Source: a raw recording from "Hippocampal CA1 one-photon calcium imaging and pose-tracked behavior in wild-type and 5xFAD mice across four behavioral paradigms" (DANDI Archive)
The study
A collection of 201 miniscope sessions from 47 mice in open-field and contextual fear tasks, gathered to ask how hippocampal CA1 cells represent place, movement, objects and context across days, genotypes and treatments.

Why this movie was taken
It is one recording of many, not chosen for its content. Wild-type female mouse H06, 7 months old, moves freely in a 44 x 44 cm arena with four fixed objects, day 3 of 4; no drug is mentioned. Dorsal CA1 is imaged through a GRIN lens; neurons express GCaMP6s (AAV, CAG promoter), brighter as calcium rises. Left: fluorescence, fixed contrast. Right: local dF/F above each pixel's 30th percentile, diffuse background subtracted, black 0 to white +9.2%; field-wide changes show only on the left. The clip covers 59.43 s from 257 s into the session, 178 frames about 0.34 s apart, each averaging 10 raw frames, so fast events are blurred. Pixels are 2.22 µm (each panel about 850 µm wide). The video was motion-corrected by the authors and lossily compressed, leaving blocky texture; bleaching is uncorrected. Scored behaviour: mean speed 0-2 cm/s, centre zone throughout; no object contact or rearing listed. No stimulus.

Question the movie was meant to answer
Which CA1 cells, if any, change their calcium signal, when and where in the field, and does this relate to the scored behaviour?

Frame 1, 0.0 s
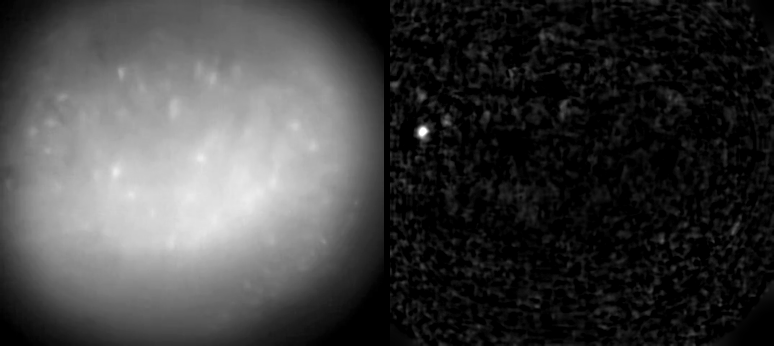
Pyramidal neurons of dorsal CA1, packed in a thin cell layer beneath the lens, receive input from CA3 and entorhinal cortex and send the hippocampal output onward. When one fires, especially in a burst, voltage-gated channels admit calcium, GCaMP6s binds it and brightens, and the signal decays over a second or so as calcium is cleared, so each flash reports recent spiking rather than single spikes. The CAG promoter is not specific to pyramidal cells, so some labelled cells could be interneurons. In other work, CA1 coding is sparse: a given place or context recruits few cells, and during immobility cells can also fire in brief population bursts with sharp-wave ripples. Here the mouse is nearly still in the centre of a familiar arena, so the recording tests which cells stay active with little movement through space.

At this moment the network is mostly quiet. One cell near the left margin is strongly active, a compact soma-sized spot at or near the top of the dF/F scale, with only faint signals near it. Other bright somata in the raw fluorescence have little matching dF/F, so they probably reflect steady baseline, such as high expression, rather than current firing. The broad glow is largely out-of-focus tissue fluorescence.

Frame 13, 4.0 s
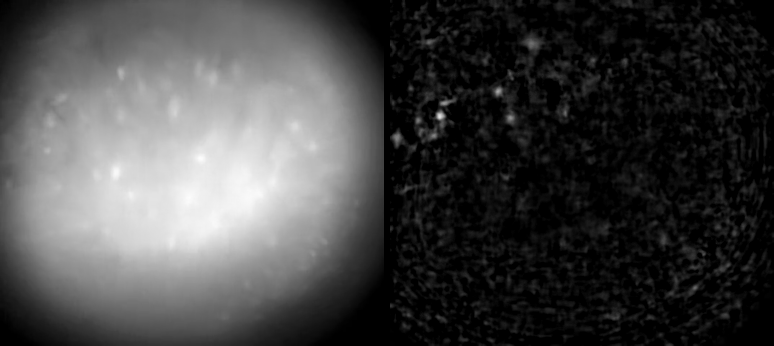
Activity has passed from the single active cell to a small, changing group of CA1 cells. The first neuron falls from its peak and loses its compact signal by 2.7 s, and its soma also dims in the raw fluorescence, as expected when spiking slows and calcium is cleared. A cell further inward rises from 1.3 s, followed by one toward the upper left margin and one nearer the first cell at 2.0 s. By 2.7 s two more small spots have lit beside that last one, and most then weaken by 4.0 s.

These onsets are staggered, which argues against one synchronous population burst, although each signal lasts too long to time spikes. With the mouse barely moving, the sequence probably reflects internally driven or non-spatial activity, but a place contribution can't be excluded. The raw background also brightens by 4.0 s, perhaps from neuropil calcium; a slight focus shift could add to this and to the streaky signals.

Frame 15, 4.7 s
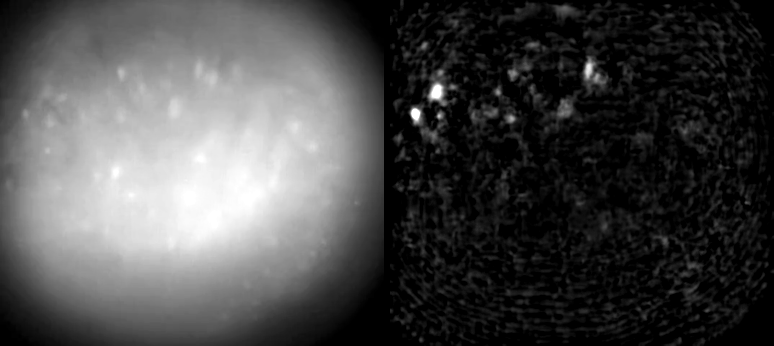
Three CA1 cells begin calcium transients almost together, so activity is now more coordinated than in the staggered sequence before. Two neighbours near the upper left margin, roughly 65 µm apart, and a third several hundred micrometres away toward the upper centre have all brightened by 4.4 s. The two neighbours climb to the top of the dF/F scale by 4.7 s, while the third gains less. A soma at the outermost cell's position also emerges in the raw fluorescence, which supports real calcium entry. The small cell that led at 4.0 s fades meanwhile.

The recruitment is wider than these three. Several fainter, softer sources join across the upper field, and the broad raw fluorescence climbs by about 10% between 3.7 and 4.4 s, most steeply on the upper left side where the cells are active. Somata stay as sharp as before, so loss of focus is an unlikely cause; calcium in neuropil and out-of-focus cells probably adds to it.

Shared input, perhaps from CA3 during a sharp-wave ripple, could recruit separated cells this way, but without field potentials this stays a guess. The lower field shows few compact transients, and no scored behaviour accompanies the change.

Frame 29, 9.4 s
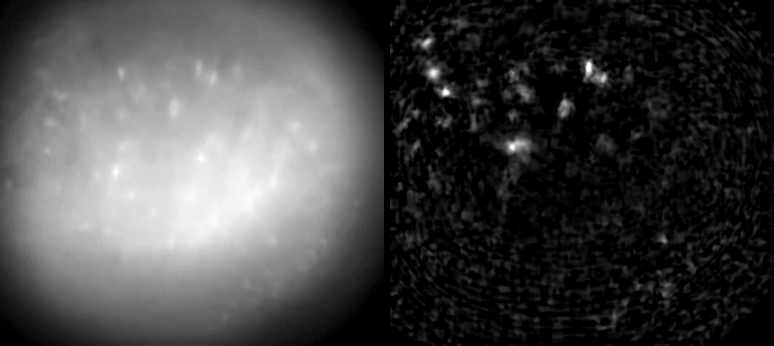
The active group turns over again, in the busiest stretch so far, and its members follow different time courses. The two upper-left neighbours stay high for two to three seconds and are weak by 9.4 s, consistent with a burst ending and calcium being cleared over roughly two to three seconds. The upper-centre cell instead keeps rising to a maximum near 8 s and is still strong at 9.4 s, longer than one brief burst should last with GCaMP6s, so it probably kept firing. This weakens the idea that a single ripple drove all three.

Other cells join meanwhile. A soma in the left-central field lights from 7.7 s, and another roughly 20 µm from the fading inner neighbour flares by 8.4 s; the small offset suggests an adjacent cell rather than the same one reactivating. Two more light toward the upper left margin by 9.4 s, one of them at the site that flashed at 1.7 s, so that neuron probably reactivated.

An oval soma below the upper-centre cell also rises slowly, so some bright somata I first attributed to steady baseline do vary. With the mouse scored as nearly still, no listed behaviour explains the turnover.

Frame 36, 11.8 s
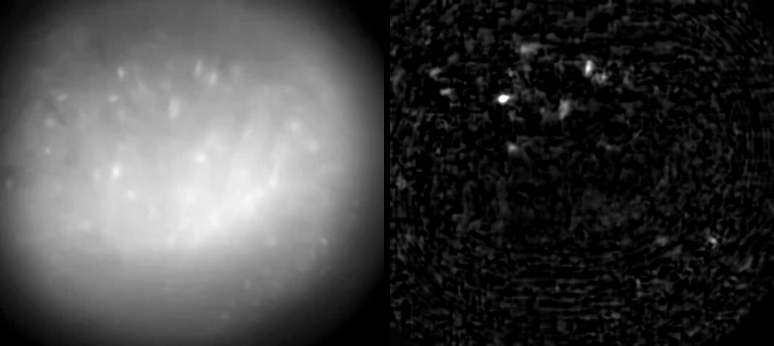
A single CA1 cell now dominates as the previous group winds down. This neuron, about 100 µm from the left-central soma and toward the upper field, is silent at 10.1 s, bright by 10.7 s and at the top of the dF/F scale from 11.1 s to 11.8 s. A matching soma emerges in the raw fluorescence, so a strong burst driving calcium entry is the likeliest cause.

The three upper-left cells dim together over about two seconds, and the left-central cell shrinks to a weak spot. Such gradual declines fit GCaMP6s decay after spiking slows. The upper-centre cell, in contrast, remains clearly elevated more than seven seconds after its onset, supporting repeated firing, although a slow baseline or focus change could contribute.

A small cell far off at the lower right appears by 11.4 s, after the new leader, so these onsets look staggered rather than population-wide. No scored behaviour marks the handover.

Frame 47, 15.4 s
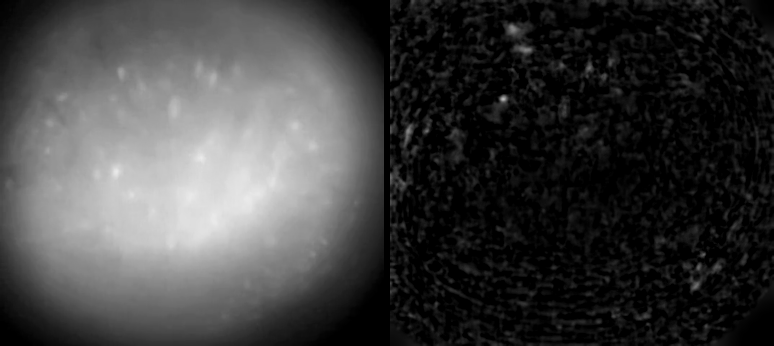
CA1 activity passes through another set of cells and then subsides, with brief recruits overlapping longer-lasting ones. The previous leader stays strong to about 13.4 s, then fades gradually to a weak spot. Meanwhile, a neuron near the left margin flares at 12.4 s and stays high to 13.4 s. It lies within about 7 µm of the cell that opened the recording, so it is probably that cell firing again, or one overlapping it in depth. As it weakens at 14.1 s, a second one roughly 40 µm further outward takes over, and both are weak by 15.4 s. The two are visible together, so this is a handover between neighbours rather than one cell shifting.

Another cell toward the upper field peaks at 13.1 s and declines over several seconds, and a diffuse source about 50 µm from it appears at 15.4 s. The upper-centre cell finally approaches baseline, about 11 s after its onset, which makes sustained or repeated spiking likelier than a single burst.

These staggered onsets, with no scored change in behaviour, suggest shifting internal drive, though small unscored movements could contribute.

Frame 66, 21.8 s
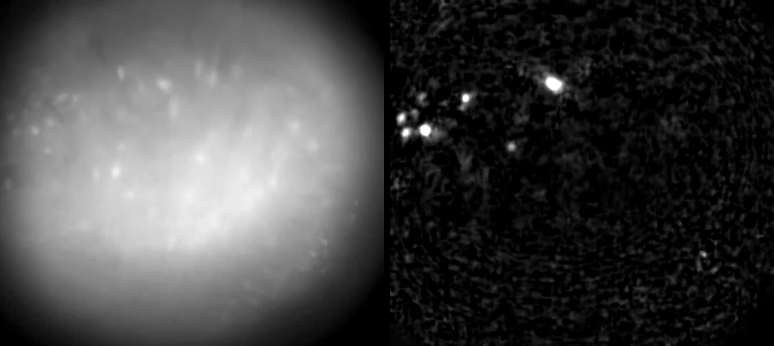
CA1 activity rebuilds from a few cells into a strong cluster of transients, mixing reactivated neurons with new ones, though fewer cells take part than at 5-9 s. A second upper-centre neuron, about 85 µm from the one active earlier, fires for the first time at 15.8 s and declines slowly. The left-central cell rises again by 16.5 s at its earlier position, peaks near 17 s and declines slowly. At 18.5 s the outer left-margin cell of 14.1 s flares again.

Three cells within about 55 µm toward the upper left margin are active by 18.8 s; the outermost of them sits where a cell fired at 2.0 s. Their relative brightness then shifts, and mainly one remains by 21.8 s, so they follow separate time courses rather than sharing one diffuse signal.

Between 20.8 and 21.2 s the second upper-centre neuron jumps to the top of the dF/F scale as three left-margin cells light, one close to the opening cell's site. Brighter somata at the two strongest sites in the raw fluorescence support calcium entry. Rises this close suggest shared input, possibly a ripple, although their order within a third of a second is blurred. The mouse stays nearly still.

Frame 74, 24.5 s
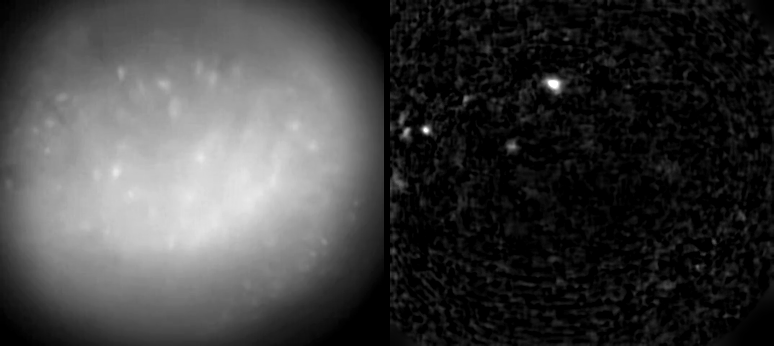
The CA1 group recruited at about 21 s is winding down as its members clear calcium at different speeds. The left-margin cells and the cell toward the upper left margin weaken steadily and almost in parallel. By 24.5 s the upper-left cell and the outer pair are faint, and the strongest left-margin cell has shrunk to a small spot, its soma also dimmer in the raw fluorescence. This gradual fall over a few seconds fits GCaMP6s decay after a shared bout of spiking.

The second upper-centre neuron outlasts its partners. It still fills the dF/F scale, but its soma in the raw fluorescence stands about 14% above its surroundings instead of about 17% at 21.8 s, so it is already declining, only slowly. Unusually slow calcium clearance, or firing that tapers off, would explain this better than steady firing. The left-central cell holds a weak, steady signal.

A few small sources at the lower right, on and off since about 16 s, brighten again at 22.8-23.2 s and weaken by 24.5 s. They do not shift sideways by more than about a micrometre, so small transients remain possible. The broad raw glow dims too, possibly from falling neuropil calcium. No scored behaviour changes.

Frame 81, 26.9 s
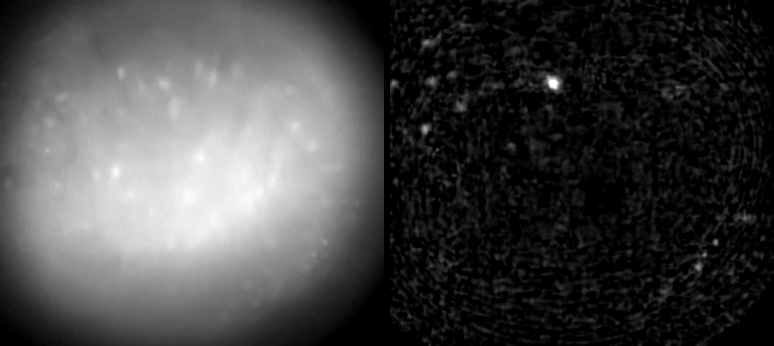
The CA1 group recruited at about 21 s has nearly finished clearing its calcium, leaving the second upper-centre neuron dominant. That cell still looks near the top of the dF/F scale, but in the raw fluorescence its contrast has fallen smoothly from about 17% to 11.5% since 21.8 s. The decline follows one slow exponential course, with a time constant near 11 s against roughly 1.5-5 s in most other cells here. One strong burst cleared unusually slowly would produce this, while ongoing spiking would have to fade just as smoothly. The left-central cell fades close to background by 26.2 s, and the strongest left-margin cell weakens to a dim, elongated spot.

Several weak sources emerge toward the upper left: one at the margin by 25.5 s, then a pair about 40 µm apart by 26.2 s. They dim by 26.9 s without reaching the strength of most earlier transients. Small bursts could explain them; the tissue there moves sideways by less than a micrometre.

The broad raw glow rises about 7% by 26.9 s without blurring the somata, so neuropil calcium is likelier than a focus shift. No scored behaviour changes.

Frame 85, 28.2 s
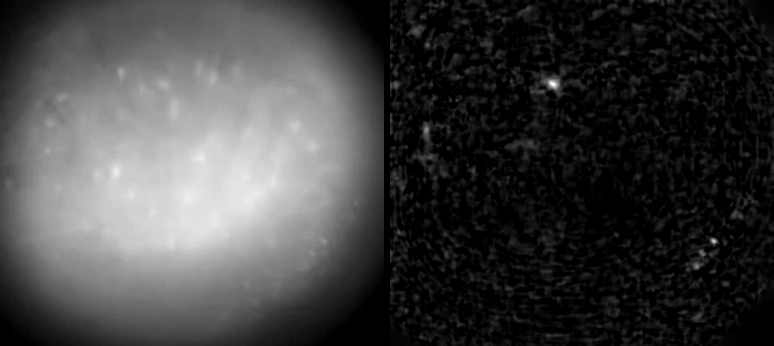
CA1 is returning to quiet, and the second upper-centre neuron goes on clearing the calcium it gained at about 21 s. Its core at the top of the dF/F scale shrinks from 27.2 to 28.2 s because its slow decline has now brought much of the spot under the display ceiling; the raw fluorescence shows no sudden break that would mark an end of firing. The faint upper-left sources sink into the background without developing into strong transients, and the left-margin cell persists only as a weak streak.

A tight group of small sources at the lower right strengthens around 27.5-27.9 s, then partly weakens. These sources also brightened together at 22.8-23.2 s, so they may be neighbouring cells sharing input. The broad raw glow dims over the same interval, as it did then. The spots hold their positions to about a micrometre, so sideways movement is not the cause, but a slight change in focus, or imperfect background removal near the lens edge, could contribute. No scored behaviour accompanies the change.

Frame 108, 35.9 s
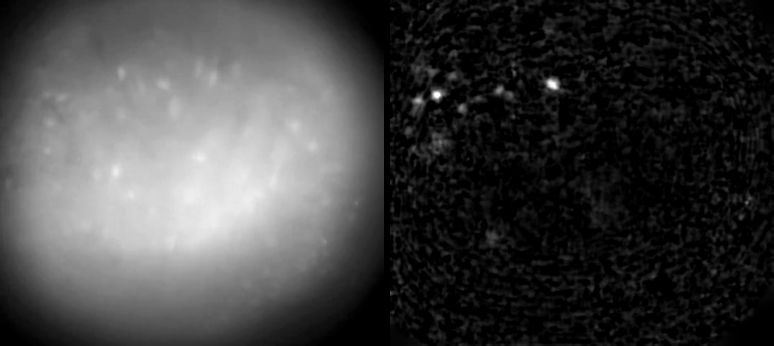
CA1 does not settle into full quiet. The upper-centre neuron fires again before its calcium has fully cleared, and upper-left cells rejoin it. The upper-centre cell is dimmer but still elevated at 29.5-30.9 s, then brighter and larger by 32.2 s, reaching the top of the dF/F scale. This partial decay and rebound at a fixed position make renewed spiking likelier than slow clearance alone.

About 250 µm away, an upper-left soma also lights by 32.2 s. By 33.2 s roughly five small sources, some elongated, surround or overlap its site. Most weaken by 34.6 s, while that soma fades and then returns strongly at 35.9 s, with a matching spot in the raw fluorescence. Weaker sources appear around it, including a pair toward the upper-centre cell. Shared excitation could favour this group, but the streaky shapes leave tissue movement possible for the weaker members.

The lower-right sources have nearly vanished by 29.5 s. No scored behaviour explains the renewed activity.

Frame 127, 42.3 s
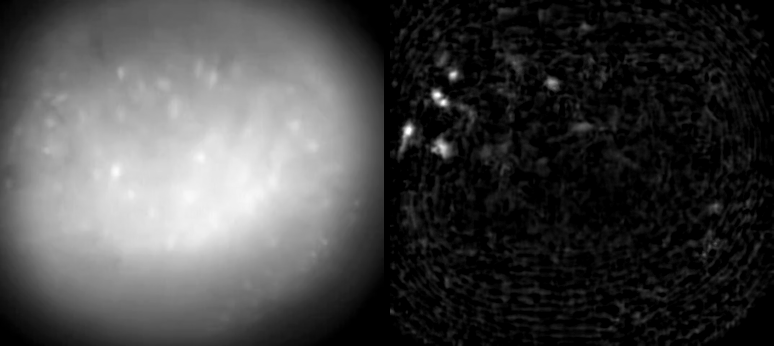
CA1 activity shifts from the slowly clearing upper-centre neuron to a changing group along the left side of the field. The upper-centre cell keeps dimming, and by 42.3 s only a soft, weak spot remains, extending the smooth decline that followed its rise near 32 s.

The upper-left soma weakens by 37.9 s while a neighbour roughly 60 µm away lights; that neighbour weakens by 40.3 s, then brightens again at 41.3 s. An outer left-margin cell flares at 36.9 s and is nearly gone by 38.9 s. Between 39.3 and 40.0 s three other cells near the left margin rise almost together, one at the opening cell's site, and all three decay by about 42 s.

By 42.3 s the outer left-margin cell and the upper-left soma are strong again at their earlier positions, so the same neurons probably reactivated. The soma has an active partner about 20 µm away, already bright at 41.3 s, and a soma further down the left side has joined.

Recurring shared input could favour this group, since some members start together, though others do not. The raw background brightens by about 7% at 42.3 s while somata stay sharp, perhaps from neuropil calcium. No scored behaviour accompanies the shift.

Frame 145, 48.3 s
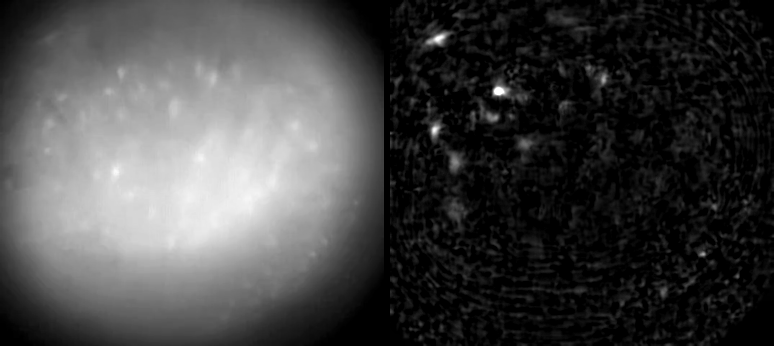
CA1 replaces its left-side group with a more scattered, staggered series of active neurons. The upper-left cells and outer left-margin cell weaken nearly together from 43.3 s, fitting calcium clearance after a shared bout. The second upper-centre neuron fades toward background by about 46 s, ending an elevation that rose in three steps, at about 16, 21 and 31 s, and declined slowly after each.

A cell roughly 100 µm from it, nearer the upper edge, flares at 43.3 s at the site that peaked at 13.1 s and decays over three to four seconds, as one burst would. A source at the far upper-left edge stays at the top of the dF/F scale from 45.7 s and weakens by 48.3 s. Its elongation may reflect a process or lens-edge distortion. At 48.3 s a compact soma between these regions is strong after a faint start at 47.3 s; it matches the cell that flared at 1.3 s, so it too probably reactivated. Another lights near the left margin.

A small lower-right source, with a matching raw spot at 44.3-45.3 s, is a likelier real transient than its predecessors, because it jumps while the broad glow is also rising. The broad left-side patch at 46.3-47.3 s could be out-of-focus calcium. No scored behaviour tracks this turnover.

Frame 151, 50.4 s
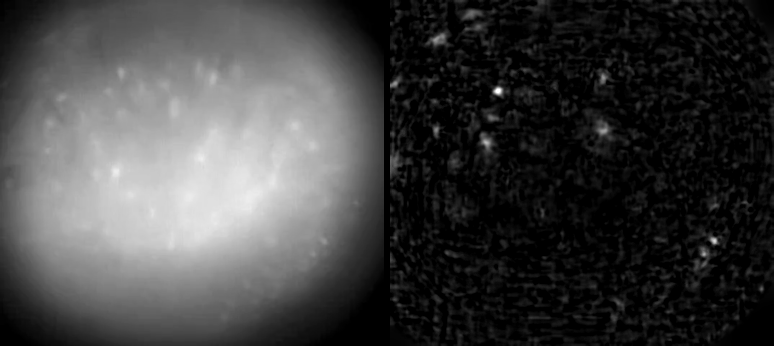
CA1 keeps turning over its active cells: the earlier left-side group clears calcium as new neurons fire one after another. The left-margin cell fades steadily to a faint spot by 50.4 s, while the compact upper-left soma shrinks only a little, so it probably kept spiking or is still clearing a larger calcium load.

About 115 µm from that soma, toward the field's interior, another cell emerges at 49.0 s and peaks around 49.4-49.7 s. A faint trail roughly 90 µm long extends from it, then fades before the soma does. This could be dendritic calcium in a process lying partly in the imaging plane, since thin processes often clear calcium faster than somata, but out-of-focus neuropil could also produce it. A separate upper-central source begins diffusely at 49.4 s and becomes a brighter core with a halo, perhaps a cell just outside focus.

Two lower-right sources about 40 µm apart are bright by 50.4 s at raw-fluorescence spots that do not shift by more than about a micrometre, although a slight focus change there remains possible. No scored behaviour explains this sequence.

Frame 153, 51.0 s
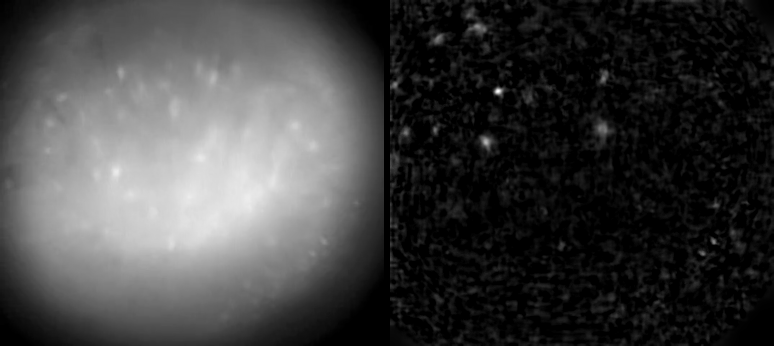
CA1 is mostly in a clearing phase, with several recently active cells losing calcium together and only one weak recruit. The compact upper-left soma remains the strongest source but shrinks slightly, and the more interior cell that peaked around 49.5 s dims only modestly. Both fit slow GCaMP6s decay, perhaps with some continued spiking. The upper-central source loses its bright core but keeps a soft halo, and the diffuse patch between the two left-side cells sinks almost into background.

Near the left margin, a weak source appears at 50.7 s and persists at 51.0 s, about 70 µm outward from the fading left-margin cell. It lies within a few micrometres of the outer left-margin cell active at 37 and 42 s, which may be having a small transient. A source at the far upper-left edge also brightens briefly at 50.7 s.

The more interior-lying features hold still, and the lower-right pair weakens within 0.7 s while its raw spots persist in place. That is fast for GCaMP6s clearance, so a slight focus change or imperfect background removal near the lens edge may account for part of the signal; sideways movement does not. No scored behaviour changes.

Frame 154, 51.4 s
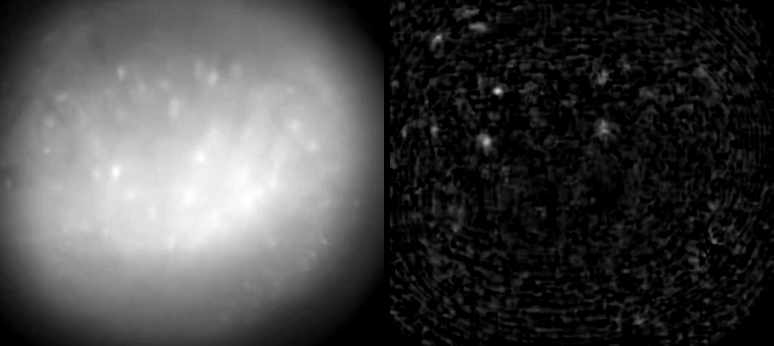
The broad fluorescence around the CA1 cells jumps by about 9% within a single frame, while few individual neurons change and no strong new transient appears. The rise is proportionally similar across the whole field, about 7-11%, and the centre looks most affected only because it was brightest already. The local dF/F, which subtracts diffuse background, shows no matching wave of active somata. A synchronous calcium rise in neuropil, the dendrites and axons around and beneath the cell layer, is a likely source. A focus shift is less likely, because raw somata stand out from the haze by nearly the same amount before and after, although some lower-right spots lose a little contrast.

The compact upper-left soma dims slightly, continuing its clearance, while the more interior cell and the upper-central source largely hold. The weak outer left-margin source nearly disappears within one frame. That is fast for GCaMP6s, so the brighter background may be masking it, or it was not a true transient. No scored behaviour accompanies the jump.

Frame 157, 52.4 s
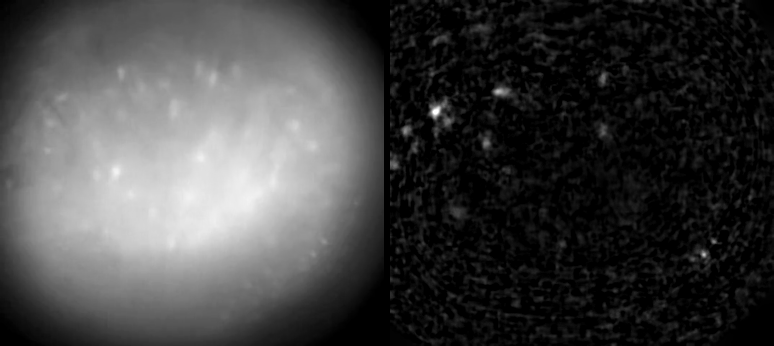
A new group of CA1 neurons starts firing near the upper left margin while the interior cells clear calcium. A small source there appears by 51.7 s and is strongest at 52.0 s. About 35 µm further outward, a neighbour is faint at 52.0 s, then reaches the top of the dF/F scale at 52.4 s. Both are visible at 52.4 s at fixed positions, so this is probably staggered recruitment of two cells, with a strong burst in the second. The weak outer left-margin source also returns at 52.4 s, which favours a small real transient there after all.

The compact upper-left soma stays active but gains an extension about 20-25 µm inward at 52.0 s. An adjacent cell may be firing; sideways movement is a poor explanation because the surrounding tissue holds still to less than a micrometre. The interior cell and the upper-central source continue to fade.

The broad glow falls back over about a second, as neuropil calcium clearing through GCaMP6s would. The lower-right sources return as it falls, so a slight focus change, or background removal near the lens edge, may still affect them. No scored behaviour accompanies the recruitment.

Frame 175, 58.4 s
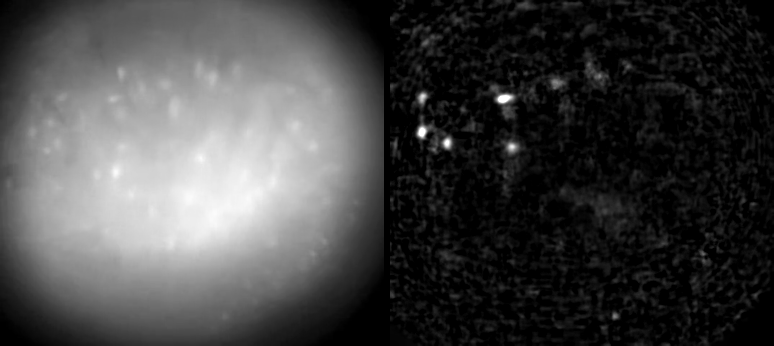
CA1 first falls nearly quiet, then recruits one of the most synchronous groups of the clip. Near the upper left margin, activity passes from the outer cell to a neighbour roughly 25 µm inward by 53.4 s, with both visible. That neighbour sits where cells fired at 2.0, 18.5 and 42 s, and it decays over about three seconds. Cells near the left margin, including one at the opening cell's site, also flash at about 54 s. By 57.1 s almost no compact source remains.

At 57.4 s, one left-side cell and the left-central cell rise weakly. By 58.4 s both are stronger, and three others have joined them, spread across about 200 µm. Most sit on sites active before: the brightest lies exactly where the leader of 11-13 s was, and another at the opening cell's site. So known cells reactivate in a new combination. Raw somata sharpen at several sites, supporting calcium entry. Shared excitation could drive this; in immobile mice, synchronous CA1 calcium events can coincide with ripples (PMC9640218), but none were recorded here.

The broad glow rises about 7% at 57.1 s, just before the group, without blurring somata. The larger jump at 51.4 s lit no such group, so the glow alone does not create these signals. The mouse remains nearly still.

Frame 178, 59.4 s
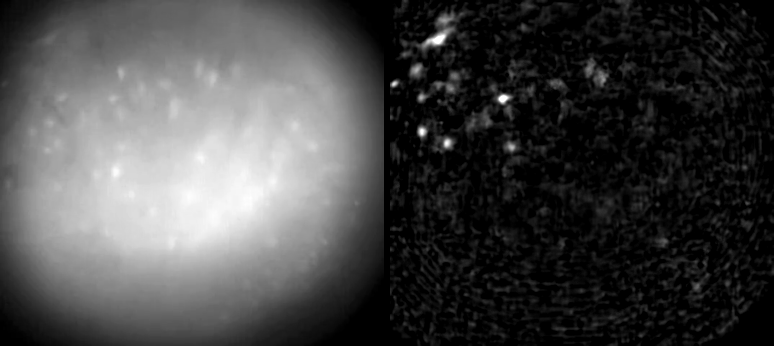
CA1's synchronous group begins clearing calcium while a second set of sources lights toward the upper left edge. The five cells active at 58.4 s keep their positions and mostly dim. The outer left-side cell and the interior cell weaken most clearly, while the brightest stays near the top of the dF/F scale, a gradual decline fitting GCaMP6s decay after a shared bout.

A source at the extreme left margin appears by 58.8 s. An elongated one at the upper-left edge is faint then but bright by 59.1 s, near where a similar source was active at 46-47 s. Softer sources emerge between them and the first group. Excitation may be recruiting more cells a few hundred milliseconds later, but the blurred shapes near the lens edge leave tissue or focus movement possible. The fixed, compact earlier cells argue against a large sideways shift.

No scored behaviour accompanies this. Across the clip, activity recurs mainly in upper and left-side cells with the mouse nearly still, so internal drive remains a plausible but untested explanation.

